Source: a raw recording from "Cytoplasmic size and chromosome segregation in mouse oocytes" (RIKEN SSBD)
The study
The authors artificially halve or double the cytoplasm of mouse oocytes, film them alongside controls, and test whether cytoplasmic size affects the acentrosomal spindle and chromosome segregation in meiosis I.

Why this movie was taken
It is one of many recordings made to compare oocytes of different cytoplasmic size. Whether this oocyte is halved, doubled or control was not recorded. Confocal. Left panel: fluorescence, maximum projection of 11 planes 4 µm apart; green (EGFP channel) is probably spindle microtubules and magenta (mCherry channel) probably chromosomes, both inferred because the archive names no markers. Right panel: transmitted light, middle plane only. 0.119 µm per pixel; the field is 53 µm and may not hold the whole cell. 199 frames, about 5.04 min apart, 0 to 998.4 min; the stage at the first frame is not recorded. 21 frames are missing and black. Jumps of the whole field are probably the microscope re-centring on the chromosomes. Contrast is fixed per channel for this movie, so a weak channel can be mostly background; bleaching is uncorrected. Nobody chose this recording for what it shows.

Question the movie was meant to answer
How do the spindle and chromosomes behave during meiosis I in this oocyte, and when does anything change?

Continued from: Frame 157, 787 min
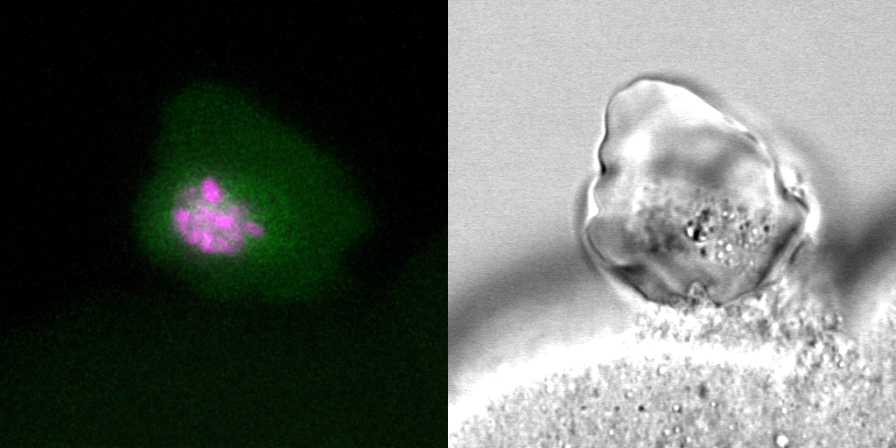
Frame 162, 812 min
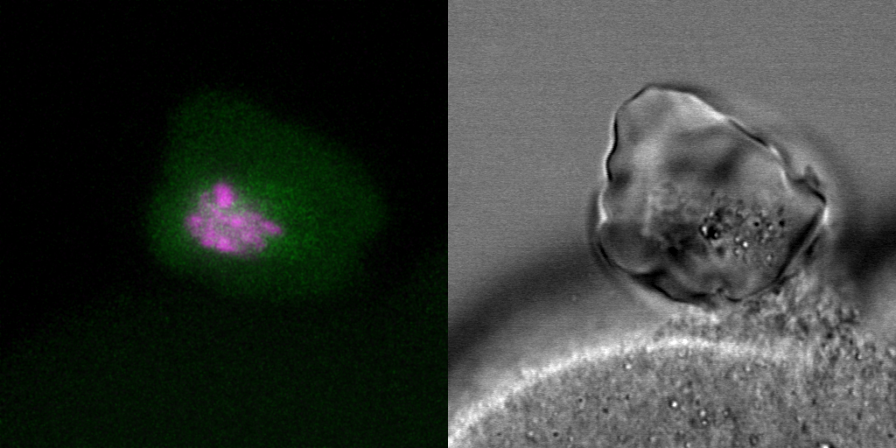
The polar body has settled into a quiet state, with its cortex and interior both nearly still. Its tapered dome, side folds and off-centre granule cluster keep the same arrangement for 25 minutes, so the quick reshaping before 761 min was probably a brief imbalance in cortical tension, not the start of sustained blebbing or fragmentation.

The chromosomes continue the slow change noted earlier. They still cover about 11 by 9 µm, but the separate bodies blur further into one lumpy mass, with one lump still projecting outward. Gradual decondensation or clumping fits, though bleaching and tilt could also soften them, and no nucleus has formed. Tubulin-like signal remains mostly diffuse, slightly stronger beside the chromosomes towards the granules; it may include a few residual microtubules, but no spindle is rebuilt.

The granular plug in the notch facing the egg has shrunk, perhaps as contact there loosens, but small focus shifts could hide it. Abscission and the egg's spindle state remain unresolved.

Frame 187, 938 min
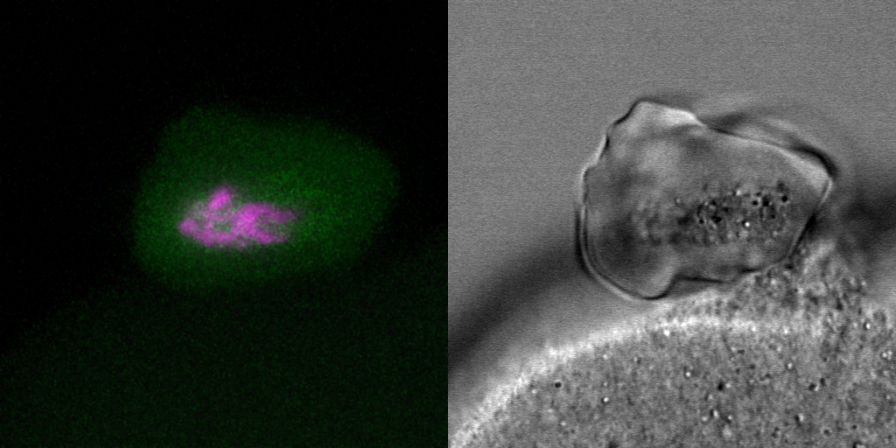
The polar body is slowly spreading alongside the egg, and its chromosomes are stretching out in the same direction. The cell widened from about 27 to 30 µm while losing about 2 µm in height. Many wrinkles on its free flank and egg-facing side smoothed by 898 min, probably as cortical tension evened out, although slight rotation could contribute; a shallow indentation on the egg-facing side at 938 min shows the cortex still yields.

The chromosomes drew out gradually from about 12 to 14.5 µm, proportionally more than the cell, with their narrow end pointing toward the granules, which also became a longer cluster. Probable microtubule signal, though weak, stays stronger beside that narrow end than on the other sides of the chromatin, so residual microtubules might pull on it; shared cytoplasmic flow could also draw out both. No spindle is rebuilt. Gaps and ragged strands now show within the chromatin, so steady merging toward a nucleus looks less likely.

Granular material still fills the gap to the egg, giving no support to my idea that contact was loosening. The egg's spindle remains out of view.

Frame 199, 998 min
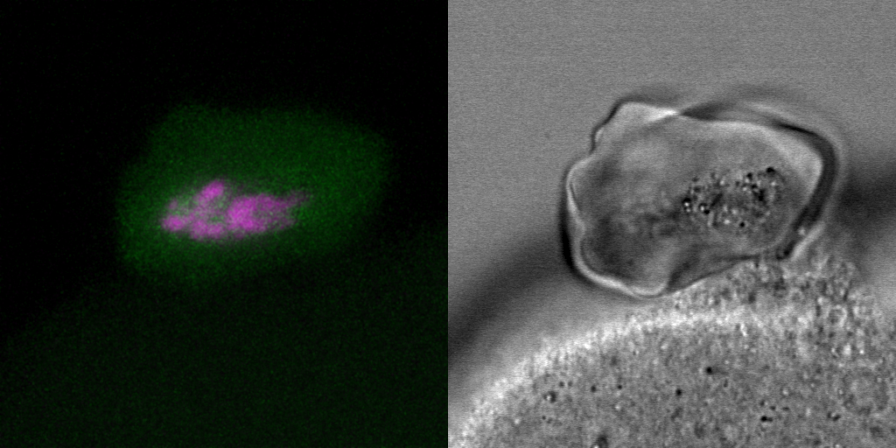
The polar body's chromosomes kept stretching while the cell around them barely changed. The chromatin lengthened steadily from about 15 to 18 µm, mostly at the narrow end, which now reaches among the granules in projection. The cell outline widened by little more than focus could explain, and the granule cluster did not lengthen, so my suggestion that shared cytoplasmic flow draws out both looks weaker. A few residual microtubules may be pulling, but the weak microtubule signal beside the narrow end faded as lengthening continued, so loosening chromosomes may simply be drifting apart; turning of the set could also lengthen its projection. No spindle is present, dense lumps remain separated by gaps, and no nucleus has formed.

The cortex is still pliable: a shallow fold deepened on the flank away from the granules after 958 min, probably through local tension.

At the end of the recording, meiosis I is complete: anaphase began roughly 7 hours after probable envelope breakdown, soon after a late-forming compact plate. The egg was last seen at metaphase II. Membrane abscission and exact chromosome segregation remain unproven. The oocyte's early curvature suggests an enlarged cytoplasm, but its treatment was not recorded, so the slow alignment cannot be linked to volume.

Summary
A mouse oocyte must build a spindle without centrioles, pull homologous chromosomes apart, and discard one set in a small polar body. Here the nucleus probably broke down between 91 and 106 min, and the nucleolus was gone by 111 min. Microtubules probably nucleated around the chromatin from 111 to 126 min, forming a mass about 30 µm long by 156 min. Bivalents then moved along this broad-ended, probably bipolar spindle for hours, gathering into a loose central band only between 393 and 434 min. Meanwhile the spindle crept toward the cortex and came to lie parallel to it, the gap shrinking from about 11 µm at 232 min to 4 µm at 529 min.

The band tightened into a plate about 10 µm deep by 519 to 529 min, and by 534 min homologues were separating. The parallel spindle raised two cortical bulges by 550 min. By 560 min it had rotated, sending one set into the forming polar body. The furrow squeezed the central spindle until its microtubule bridge broke, most likely between 640 and 650 min. The egg formed no nucleus; a second spindle with ordered chromosomes was visible at 701 min and largely left view by 731 min. The polar body lost its spindle, while its chromosomes stayed lumpy and stretched by 998 min.

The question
The movie answers this partly. Timing is clear: probable envelope breakdown at 91 to 106 min, spindle growth from about 115 to 160 min, slow cortical approach from 232 to 529 min, delayed congression from 393 to 529 min, anaphase between 529 and 534 min, polar-body extrusion from 560 min, and apparent metaphase II at 701 min. The frames at 529 and 615 min show the compact plate, then two separated sets with no obvious laggard.

Pole organization, kinetochore attachments and checkpoint activity are inferred. Overlap in projection prevents chromosome counts, so segregation accuracy is unproven. Membrane abscission is unresolved, and the egg's later state lies outside the field. The treatment was not recorded, but early cortical curvature fits a cell about 90 µm across, against about 72 µm for two companion oocytes, or roughly twice the volume. Its aligned spindle was also longer, 28 to 30 µm against 22 to 24 µm. Doubling is therefore likely but unproven, and one oocyte cannot show that volume slowed its alignment.

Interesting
1. Bivalents stayed loosely arranged for about seven hours, yet anaphase followed within 5 to 15 min of a compact plate. The checkpoint may have waited for the last attachments, or timing may be coincidental: mouse meiosis I is thought to tolerate a few misaligned bivalents (PMC3898714). The sequence is well supported; the cause is not. Imaging Mad2 with kinetochores, inhibiting Mps1 and counting egg chromosomes would test this.

2. The cortex bulged over both chromosome sets before one side won as the spindle rotated. In mouse anaphase II, cortical attraction of both sets and furrow ingression break this symmetry by chance (PMC8448345); here, unusually, it appears in meiosis I, where anaphase spindles have been described as perpendicular to the cortex (PMC6168559). I am confident of the rotation, much less of its driver. Actin and myosin imaging, with local myosin inhibition, could test it.

3. The polar body's chromatin lengthened from about 12 to 18 µm after 812 min without a visible spindle or nucleus. Residual microtubules, loosening chromatin or turning could explain this; weak microtubule signal beside the stretching end fits the first but faded later. I am fairly sure of the projected lengthening only. Three-dimensional measurement, nocodazole, and lamin and cell-death markers would help distinguish these.

